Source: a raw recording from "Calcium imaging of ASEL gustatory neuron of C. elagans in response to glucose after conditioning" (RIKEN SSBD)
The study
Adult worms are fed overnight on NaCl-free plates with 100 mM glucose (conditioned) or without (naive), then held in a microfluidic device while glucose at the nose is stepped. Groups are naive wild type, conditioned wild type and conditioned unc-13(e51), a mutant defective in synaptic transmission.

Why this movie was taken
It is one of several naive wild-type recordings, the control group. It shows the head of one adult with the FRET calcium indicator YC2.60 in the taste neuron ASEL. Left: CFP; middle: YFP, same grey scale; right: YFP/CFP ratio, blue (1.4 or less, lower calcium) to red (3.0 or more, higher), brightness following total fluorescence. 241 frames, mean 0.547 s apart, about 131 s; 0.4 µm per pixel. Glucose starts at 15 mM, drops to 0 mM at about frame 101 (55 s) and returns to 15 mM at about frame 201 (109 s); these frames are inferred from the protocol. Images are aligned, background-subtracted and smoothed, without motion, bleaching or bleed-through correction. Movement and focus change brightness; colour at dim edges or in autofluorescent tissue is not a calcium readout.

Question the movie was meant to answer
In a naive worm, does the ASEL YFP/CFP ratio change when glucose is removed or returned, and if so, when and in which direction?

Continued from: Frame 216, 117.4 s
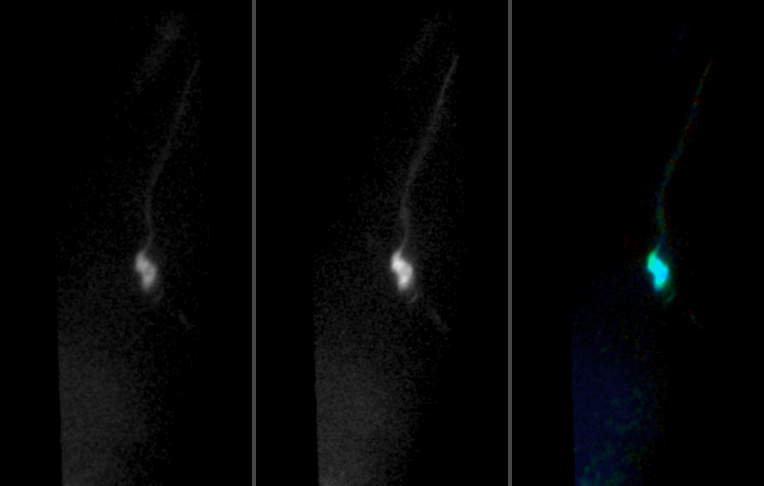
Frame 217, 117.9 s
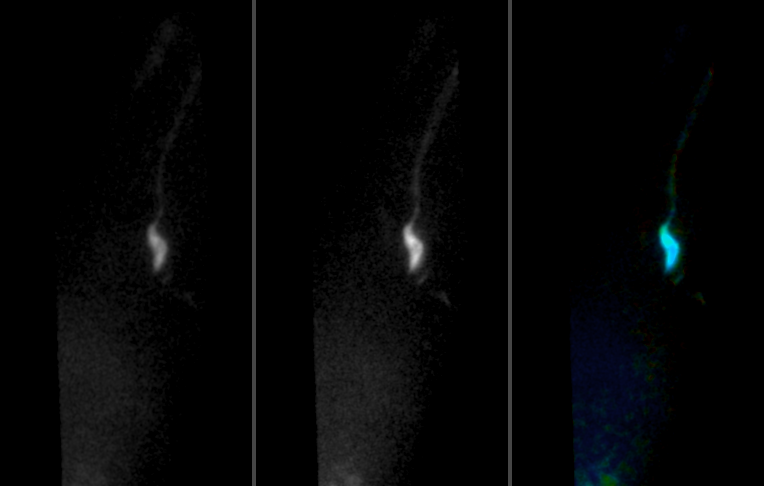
ASEL stays close to rest, with most of its soma at about 1.75–1.8, perhaps a shade lower toward the rear. That difference is within movement-linked flicker, so it adds no secure calcium loss. Voltage-gated entry probably remains low and extrusion is holding calcium near the 1.7 baseline, about 9 s after the inferred glucose return.

The head continues to slide forward. The soma moves farther toward the nose and sideways and becomes slimmer and longer, and the tissue behind advances with it. The dendrite spans a shorter visible distance because more of it has left the recorded field, so it gives no evidence that the head is compressed; a forward push by the body is the simpler reading.

The higher rim at the soma's rear has mostly gone while the front stays slightly higher, again suggesting a changing view rather than local calcium entry.

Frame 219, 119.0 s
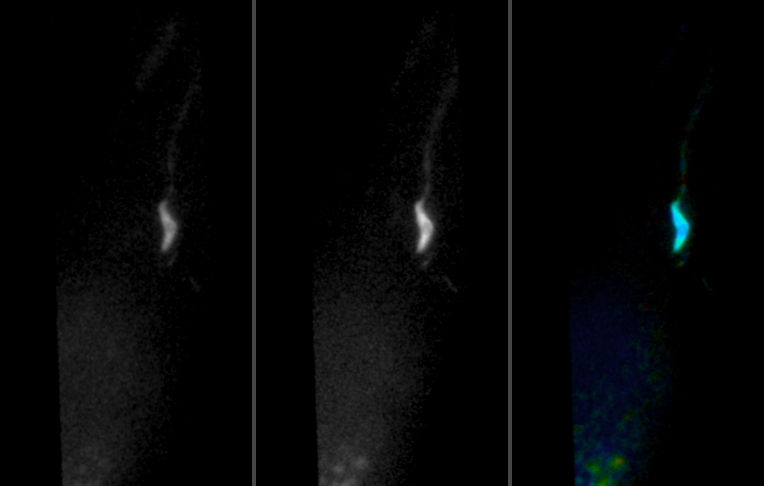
ASEL stays close to rest as its position shifts. Most of the soma still reads about 1.75–1.8, with slightly lower values at its bend, so there is no secure further calcium change about 10 s after the inferred glucose return. Voltage-gated entry is probably still low and balanced by extrusion just above the 1.7 baseline. This persistence makes the preceding fall look less like a brief movement artefact, but it does not show that glucose caused it.

The soma, nearby axon fragments and tissue behind continue moving toward the nose, and the soma also shifts sideways and slims, probably through a forward slide of the whole head. Bright granules behind, probably in the gut, come back into the field, as they did during the earlier forward slide. The higher reading at the soma's front evens out toward both ends, again favouring a changing view over local calcium entry.

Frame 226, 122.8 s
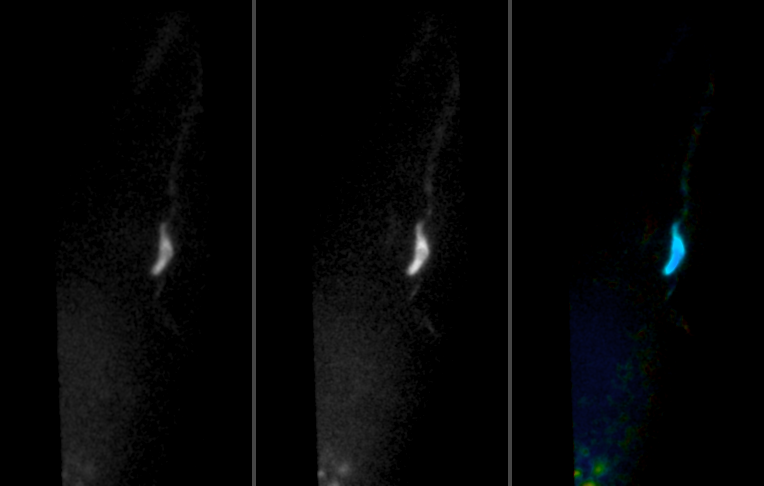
ASEL completes its return to resting calcium about 14 s after the inferred glucose return. The somatic ratio flickers up to roughly 1.9 toward the front at 119.5 s, is near 1.8 by 120.1 s, then eases to about 1.7–1.75 by 122.8 s, when the soma also looks more even. Extrusion has probably cleared the remaining excess, leaving low voltage-gated entry balanced by pumping, at the same level ASEL held before its rise near 55 s. Arriving back at that level also argues against much cumulative bleaching.

The last drop is small and coincides with movement. The soma moves briefly toward the nose, then slides back with the axon fragments, mostly between 120 and 122 s, probably as head muscle relaxes. The low ratio persists once the soma nearly stops, so it is probably real. The slow finish fits glucose ending an off-response, but would equally fit adaptation or fading network drive.

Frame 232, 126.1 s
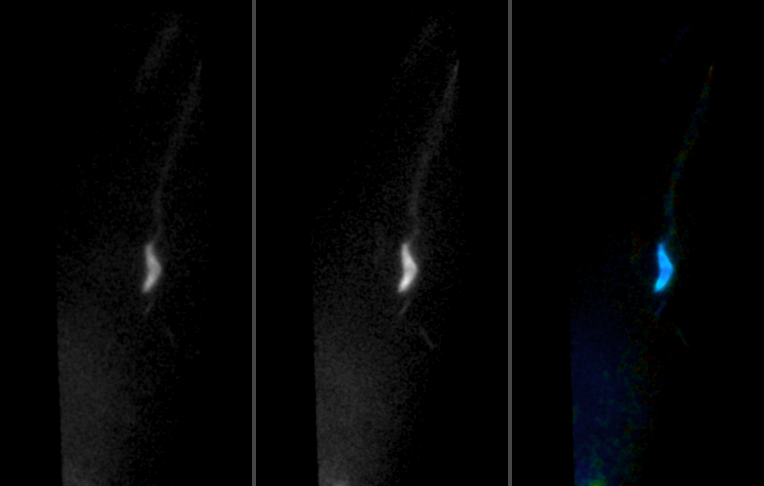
ASEL holds near-resting calcium about 17 s after the inferred glucose return. Most of its soma reads 1.65–1.7, a shade below 122.8 s, with the lowest values at the bend by 126.1 s. Low voltage-gated entry and extrusion are probably almost back in balance, with no renewed rise. The ratio now lies slightly under the 1.7 seen before glucose removal. The difference is no larger than previous movement-linked flicker, and YFP has dimmed a little without CFP brightening, so it is not convincing evidence of lower calcium. The bend's low reading becomes clearer again as the cell shifts, so it more likely reflects a fixed structure or changing view than local calcium clearance.

The soma slides gradually away from the nose, the dendrite straightens, and more of it returns to the field as the head settles back. The ratio's persistence through this slide supports a genuine return to rest. It still cannot show whether glucose caused the fall or merely coincided with adaptation already under way.

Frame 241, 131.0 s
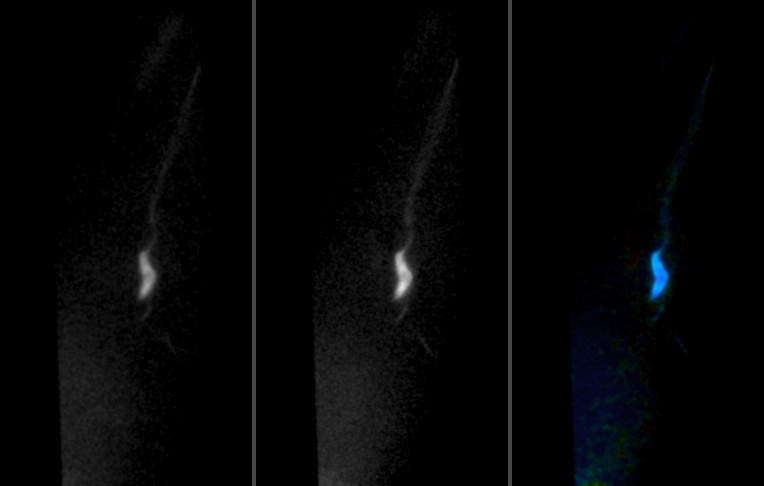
ASEL ends the recording at rest, about 22 s after the inferred glucose return. Its somatic ratio eases on slowly from about 1.65 to 1.6, with low voltage-gated entry probably balanced by extrusion. That is about 0.1 below the level before glucose removal, too little to show active suppression, and slight YFP fading could contribute. The bend reads lowest again while the soma slides slowly away from the nose and sideways, so a fixed structure or viewing angle remains likelier than local clearance.

Over the whole movie, this naive ASEL's ratio rises rapidly around glucose removal, stays elevated for the whole glucose-free period despite partial decline, and returns to rest after glucose comes back. The earlier transient in 15 mM glucose shows that glucose does not simply hold calcium low. Still, three other naive recordings rise within about a second of the same removal and fall within a few seconds of the return, so an off-response locked to the switch is much likelier than chance spontaneous activity. Whether glucose itself, osmolarity or flow is the trigger remains open. In one conditioned unc-13 worm ASEL also rises at the removal, so that response did not need normal synaptic release; being conditioned, it cannot directly settle the naive case.

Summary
ASEL's ciliated dendritic ending samples chemicals at the nose, beyond the recorded field. In other work, salt-evoked cGMP signalling depolarises the cilium and opens EGL-19 calcium channels [PMC6401061]; extrusion then restores rest. The same final steps probably operate here. YC2.60 reports calcium as YFP/CFP ratio.

In nominal 15 mM glucose, ASEL's somatic ratio drifted from about 2.0 to 1.7 by 22 s. It then rose to about 3.1 at 35–37 s without a scheduled step, and recovered to 1.7 by 54.6 s. Within a frame of the inferred glucose removal (55 s) it began to climb, reaching about 2.8 by 57 s. Calcium stayed high until about 81 s, then stepped down to a plateau of 2.3–2.5 from about 85 to 109 s. From about a second after the inferred glucose return (109 s), the ratio fell to about 1.9 by 115.2 s and 1.7 by 122.8 s, ending near 1.6. Reciprocal CFP and YFP changes support real calcium swings. The head slid repeatedly, most strongly between about 108 and 122 s.

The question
Yes, in this worm. ASEL's ratio rises at glucose removal, from 1.7 at 54.6 s (frame 101) to about 2.8 at 57.3 s (frame 106), and stays raised until glucose returns. It falls after return, from about 2.4 at 109.7 s (frame 202) to 1.9 at 115.2 s (frame 212) and 1.7 at 122.8 s (frame 226). These directions fit an off-response ended by glucose.

A comparable rise at 24–35 s and a partial fall at 81–85 s had no scheduled step, so this movie alone could not exclude coincidence. Three other naive recordings make coincidence unlikely: each has its fastest rise within about a second of the removal switch, stays above baseline, and falls within a few seconds of the return. What remains unproven is the trigger, because flow or osmotic change accompanies each step; mock and osmotically matched switches are needed.

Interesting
1. ASEL produced a large transient in nominally constant glucose (24–54 s), climbing over about 10 s, much more slowly than the step-locked rise. It could be intrinsic or network-driven activity. Another naive worm shows a similar transient near 5 s, so this is not unique. I am confident of the calcium rise, but not its source. Record naive wild type and naive unc-13 without steps, adding unc-31 to test peptide release.

2. ASEL's calcium fell in stages: high until 81 s, a lower plateau, then rest after glucose return. The other naive worms also decline only partly before the return, which suggests partial adaptation with lasting depolarisation. I am fairly sure of the stages, but unsure of the mechanism. Vary the glucose-free interval; a fall that follows each return would implicate glucose. Voltage imaging could separate reduced depolarisation from calcium-channel inactivation. YC2.60's tight binding, near 40 nM [PMC4243560], may compress the peaks, so a lower-affinity sensor would show them better.

3. In one conditioned unc-13 recording, ASEL still rises at glucose removal and falls after the return. This could mean that ASEL, or a route needing no UNC-13, detects the step. Confidence is low because it is one worm and conditioned, not naive. Record naive unc-13 and unc-31 worms with real and mock switches.

